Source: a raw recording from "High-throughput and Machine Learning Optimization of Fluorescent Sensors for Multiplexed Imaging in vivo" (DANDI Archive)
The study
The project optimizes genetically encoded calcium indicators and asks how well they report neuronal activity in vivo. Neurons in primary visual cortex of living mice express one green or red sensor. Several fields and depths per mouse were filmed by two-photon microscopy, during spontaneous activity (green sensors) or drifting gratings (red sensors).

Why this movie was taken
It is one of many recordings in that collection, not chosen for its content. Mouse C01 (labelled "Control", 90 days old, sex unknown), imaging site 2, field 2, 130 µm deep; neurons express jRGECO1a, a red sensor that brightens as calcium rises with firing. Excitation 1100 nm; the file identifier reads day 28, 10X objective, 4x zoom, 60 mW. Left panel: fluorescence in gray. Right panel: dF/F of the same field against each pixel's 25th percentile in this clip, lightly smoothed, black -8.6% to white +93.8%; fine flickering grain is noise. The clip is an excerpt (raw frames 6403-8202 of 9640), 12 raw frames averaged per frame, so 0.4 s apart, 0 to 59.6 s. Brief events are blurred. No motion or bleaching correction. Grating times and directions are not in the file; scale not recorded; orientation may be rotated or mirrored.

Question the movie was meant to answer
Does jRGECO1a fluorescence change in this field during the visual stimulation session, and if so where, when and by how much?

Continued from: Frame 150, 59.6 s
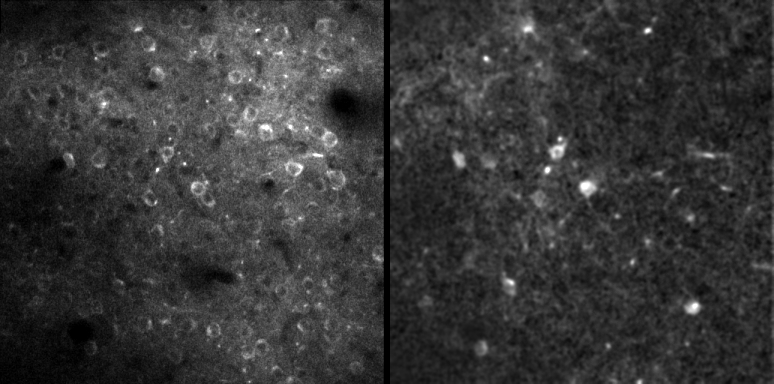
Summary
Visual cortex neurons admit calcium when they spike. jRGECO1a binds it and brightens, then dims as pumps and buffers clear it. Over the minute, firing stayed mostly sparse and passed from cell to cell. The upper-right neuron burst at 9.6 s and 14.8–16.4 s with a process lit beside its soma, a left-hand neuron fired with fine branches at 19.6 s, and a right-hand neuron saturated with radiating dendrites at 29.2 s. An upper-left neuron saturated at 26.0 s and was strong again at 30.4 and 31.2 s. One left-of-centre neuron fired repeatedly, at 2.4, 14.8–15.6, 41.6 and 46.0–49.6 s; dips between peaks imply renewed spiking. Neuropil, the mesh of axons and dendrites, rose and fell, notably around 5.2, 16.0–16.8, 21.6, 37.6, 38.4 and 54.4 s, consistent with varying shared input. Near-silence came at 32.8, 45.2 and 57.6 s. The two rapid field-wide waves at 37.2–38.8 s were probably brief volleys of shared input, since rings and vessels kept their places. At 59.6 s a central neuron and several others fired.

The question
The movie answers this partly. Fluorescence does change: individual somata brighten in place, several beyond the +93.8% display limit, so their true peaks are unknown. Clear cases are the upper-right, left-of-centre and lower-right somata at 14.8–15.2 s, the right-hand neuron at 29.2 s and the central neuron at 59.6 s. At 36.4 s mainly the lower-left pair is raised, and modestly, and at 38.8 s most cells are near baseline. Neuropil changes are weaker, from about -4% to +17% of baseline; slight movement touches the upper margin at 4.4–5.2, 21.2–22.0, 44–45.6 and 52–54 s, and small depth changes cannot be excluded. Amplitudes are relative to each pixel's 25th percentile, and 0.4 s averaging flattens brief events. Because grating times and directions are missing, the movie cannot show whether any response was visually driven or direction-tuned.

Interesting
First, a few right-of-centre somata stay bright in raw fluorescence throughout yet never exceed about 17% dF/F, no more than the neuropil, while other bright cells in the same cluster reach over 60%. The silent ones may express more sensor, fire tonically (perhaps interneurons), or hold sensor that no longer responds to calcium. The pattern is clear, the cause unknown. Cell-type markers with targeted electrical recording would separate these.

Second, processes light up with their somata at 6.8, 14.8, 19.6, 29.2, 48.4 and 50.4 s, and the branches vanish within about 0.8 s, at 19.6 and 29.2 s while the soma stays raised. Back-propagating spikes and faster clearance in thin dendrites would explain this; I am moderately confident. Faster imaging of soma and dendrite, with the dendrite traced in a volume, would test it.

Third, neuropil dF/F swings across the field from -1% to 17%, 3%, 15% and 6% between 36.8 and 38.8 s. Rings and vessels hold position, steadily bright somata gain only about half as much as neuropil, and single somata elsewhere fall as fast, near the sensor's roughly 0.4 s half-decay [PMC4846379]. Coherent neuropil activity, known in this area [PMC5519560], is therefore the likelier reading; whether gratings or arousal drove it is a guess. Recording running, pupil size and grating times, with a calcium-insensitive second label to track focus, would settle it.

